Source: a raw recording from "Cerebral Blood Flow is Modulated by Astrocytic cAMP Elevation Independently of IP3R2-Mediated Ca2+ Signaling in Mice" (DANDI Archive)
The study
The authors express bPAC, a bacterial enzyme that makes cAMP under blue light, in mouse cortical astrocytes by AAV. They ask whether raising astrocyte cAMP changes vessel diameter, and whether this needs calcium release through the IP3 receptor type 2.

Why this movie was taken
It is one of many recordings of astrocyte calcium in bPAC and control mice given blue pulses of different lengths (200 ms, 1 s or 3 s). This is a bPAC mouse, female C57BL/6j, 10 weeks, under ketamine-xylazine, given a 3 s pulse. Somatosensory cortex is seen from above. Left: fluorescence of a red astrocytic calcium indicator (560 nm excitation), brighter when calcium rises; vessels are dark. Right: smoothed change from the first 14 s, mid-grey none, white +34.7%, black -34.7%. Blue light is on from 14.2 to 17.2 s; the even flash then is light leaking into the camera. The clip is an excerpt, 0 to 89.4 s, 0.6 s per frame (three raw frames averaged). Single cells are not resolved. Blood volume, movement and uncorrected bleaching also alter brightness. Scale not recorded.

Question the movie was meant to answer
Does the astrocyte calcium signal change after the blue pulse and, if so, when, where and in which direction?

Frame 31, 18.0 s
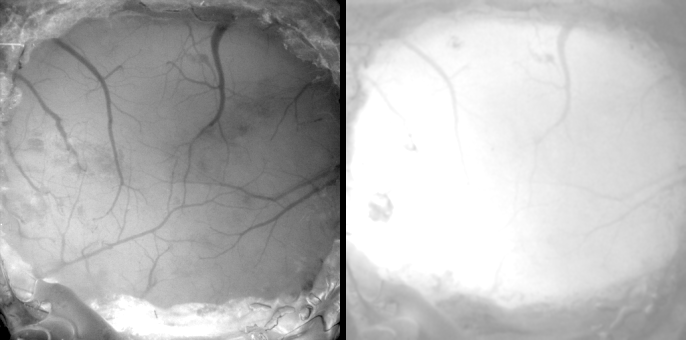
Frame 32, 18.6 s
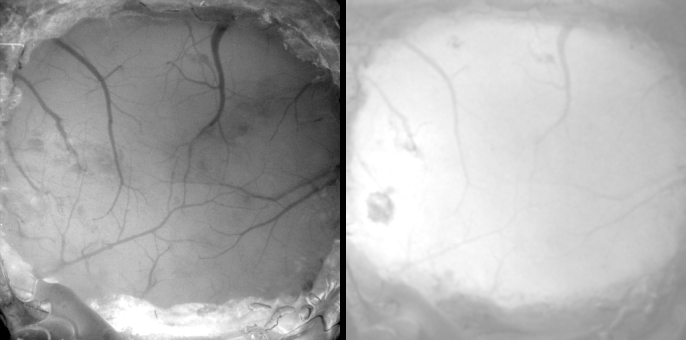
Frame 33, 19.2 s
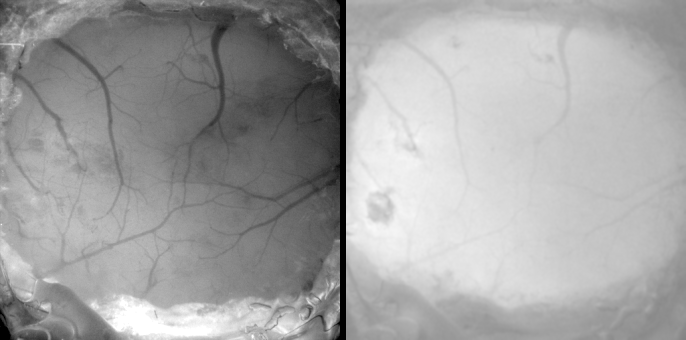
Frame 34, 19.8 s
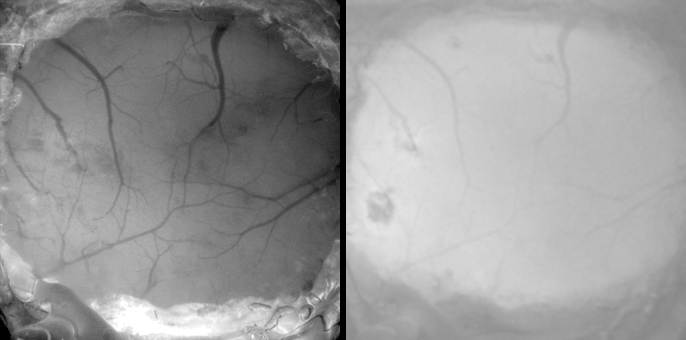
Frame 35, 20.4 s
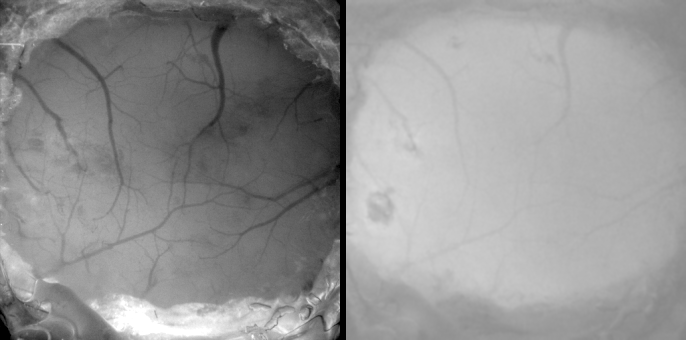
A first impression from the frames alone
Two-phase return: a decline over seconds, then a tail lasting about a minute. Seen: the map loses most of its brightness between 18.0 and 24.0 s, yet the cortex stays lighter than its margins for tens of seconds, at 28.8, 40.2, 51.6 and 67.8 s. Notes show a 3.5 s decay to baseline underpredicting the signal by 28.8 s. Inference: an initial release burst may be followed by weak release or slowed clearance sustained by long-lived cAMP/PKA. Slow indicator recovery or a haemodynamic offset remain alternatives. The two phases may have different sources, for example IP3R2 stores first and entry or another pathway second.

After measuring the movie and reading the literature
Astrocyte calcium signal falls fast, then lingers
In all three mice given a three-second light pulse that makes the messenger cAMP in astrocytes, the calcium indicator's brightness fell quickly for a few seconds but stayed slightly raised for about 50 seconds or more, which two control mice given shorter pulses did not show.

The control this claim most needs, a 3 s pulse without bPAC, was not available, and nothing here separates calcium from blood volume. Within those limits the first reader's observation holds.

In this mouse the red astrocyte signal falls from +32% to +10% between 18 and 24 s, then stays at +7% at 28.8 s, +6% at 51.6 s and +2% at 89 s. One exponential fitted to the early fall would leave 2% at 28.8 s. Two phases are preferred under all four baselines tried and in 99 of 99 blocks of cortex. Frame averaging, gamma and 8-bit coding do not create such a tail. Averaging over unresolved cells could. How long the tail lasts depends on the bleaching correction: its time constant is 52 s raw and 167-482 s corrected.

It repeats in 3 of 3 mice given 3 s with bPAC: the raw signal stays above 1% until 69 s, 81 s and the end of the clip. Controls given 1 s or 200 ms show neither rise nor tail, 2 of 2. The main mouse given 200 ms has a much shorter slow phase and sinks to -7.5%. Longer light went with a longer tail, but that is one pair of sessions with different starting brightness.

Some measurements go the other way. Corrected by its own rising baseline, the male's tail shortens to 21 s and ends at -3%. In that movie a vessel-width proxy changed by 30%, though it moved little in the other three bPAC movies. In the 200 ms movie a dimming crosses the cortex, and the late map no longer resembles the early one. Blood volume may therefore shape the tail, although dilation should dim tissue rather than brighten it.

I favour a calcium burst that stops quickly, followed by a weak elevation held up by lasting cAMP signalling, at about even odds. The brightness tail is seen; its being calcium, and cAMP's role, are untested. bPAC-driven cAMP signals halve in about ten seconds in neurons. Against a general cAMP drive, noradrenaline-evoked astrocyte calcium needs alpha-1, not beta, receptors. A mixture of brief and long cell responses could draw the same curve. Separate sources, IP3R2 stores then entry, cannot be tested without knockouts.

The nearest paper I opened, PMC8019746, reports 37 s returns after brief Gq light in single astrocytes. What is left as new is the two-step shape under a cAMP enzyme, in three mice. The source paper could not be opened and may well plot it. This is a new case of a known kind.

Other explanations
(1) Mixture of briefly and lengthily responding cells, about 20%, overlaps with the main account. For: Opto-Gq astrocyte events take 37 s (positive) or 22 s (negative neighbours) from peak to offset; cells are unresolved here, so spatial averaging could make the two-phase shape. Against, weakly: nearly uniform tail/early ratio over blocks that each hold many cells.
(2) Haemodynamic offset as main cause, about 15%. Against: dilation should dim the tissue; the vessel-width proxy moved 3% or less in 3 of 4 bPAC movies. For: in 1 of 4 (male 3 s) it changed by about 30%, when edges and tissue brighten unequally; capillary volume is unmeasured; in the 200 ms movie a dimming crosses the cortex (zero crossing 48 s at the top, 55 s lower) and the 45-55 s map no longer matches the early one (r 0.04, then -0.69).
(3) Slow indicator release or blue photoactivation, about 5%. Against: half-times 0.12-0.41 s and 0.56-0.94 s for R-GECO1/RCaMP1h; no post-pulse rise in 2 of 2 controls. For: indicator unnamed, no 3 s control.
(4) Bleaching: wrong sign; controls fall 3-4.5% a minute.
(5) Calcium-independent cAMP or pH effect on the indicator, about 5%; untested.
(6) Distinct sources (IP3R2 stores, then entry), about 10%; a sub-case of the main account, untestable here.

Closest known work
PMC8019746 (opened), nearest: 1 s light on Optoα1AR astrocytes gives calcium transients with 4.9 s rise and 36.7 s peak to offset, longer than spontaneous ones (17.2 s). Same: brief light, cortical astrocytes in vivo, tens of seconds' return. Differs: Gq not cAMP, single cells, no two-phase fit in the passages read. Left as new, relative to it: the two-step shape and its length under a cAMP enzyme, in 3 mice.
PMC6981284 (opened): with 120 s noradrenaline-fibre stimulation, astrocyte calcium lasts 66 s and cAMP 119 s. Same: cAMP outlasts calcium. Differs: natural transmitter, long stimulus; in shorter stimulations calcium was blocked by an alpha-1 blocker, not a beta blocker, which speaks against cAMP being a usual driver of calcium there.
PMC4169180 (opened): optoβ2AR in cultured astrocytes, calcium perhaps through cAMP-EPAC-PLC. Differs: culture, receptor.
PMC8522238 (opened): bPAC current half-decay 10 s in neurons; no calcium.
PMC5544736 (opened): bPAC response duration follows light duration, HeLa cells.
PMC12554215 (opened): red-light cyclase in cortical astrocytes causes LTP without needing IP3R2, plus haemodynamic increases.
PMC10487464 (opened): Opto-Gq and vessels.
PMC9881222 (opened): astrocyte calcium and cAMP surges on serotonin neuron activation.
PMC3586699 (opened): red indicator kinetics and photoactivation.

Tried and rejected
Rejected as causes: bleaching (wrong sign), LED afterglow (absent in 2 of 2 controls), drift, display clipping. Processing: a pure one-phase signal passed through three-frame averaging, gamma and 8-bit coding came back unchanged (2.07% true, 2.06% decoded at 28.8 s), so temporal averaging and encoding do not make the tail. Spatial averaging over unresolved cells could. The excerpt hides the end of the tail in the main movie and starts 51 s into the raw recording, leaving only 14 s of baseline. Single exponential plus constant does nearly as well in the main movie with own-slope correction (BIC -75 v -95), so 'plateau' is a fair description there; with control correction it loses in the other two 3 s movies, and with the male movie's own slope every model fits poorly. Stretched exponential fits worse in the 3 s movies. Vessel darkness follows tissue brightness, so is not a haemoglobin readout. Pre-pulse ripple power was contaminated by the flash and is not used. The block-wise two-phase fit in a check was not run on the controls; only the 3% threshold was.

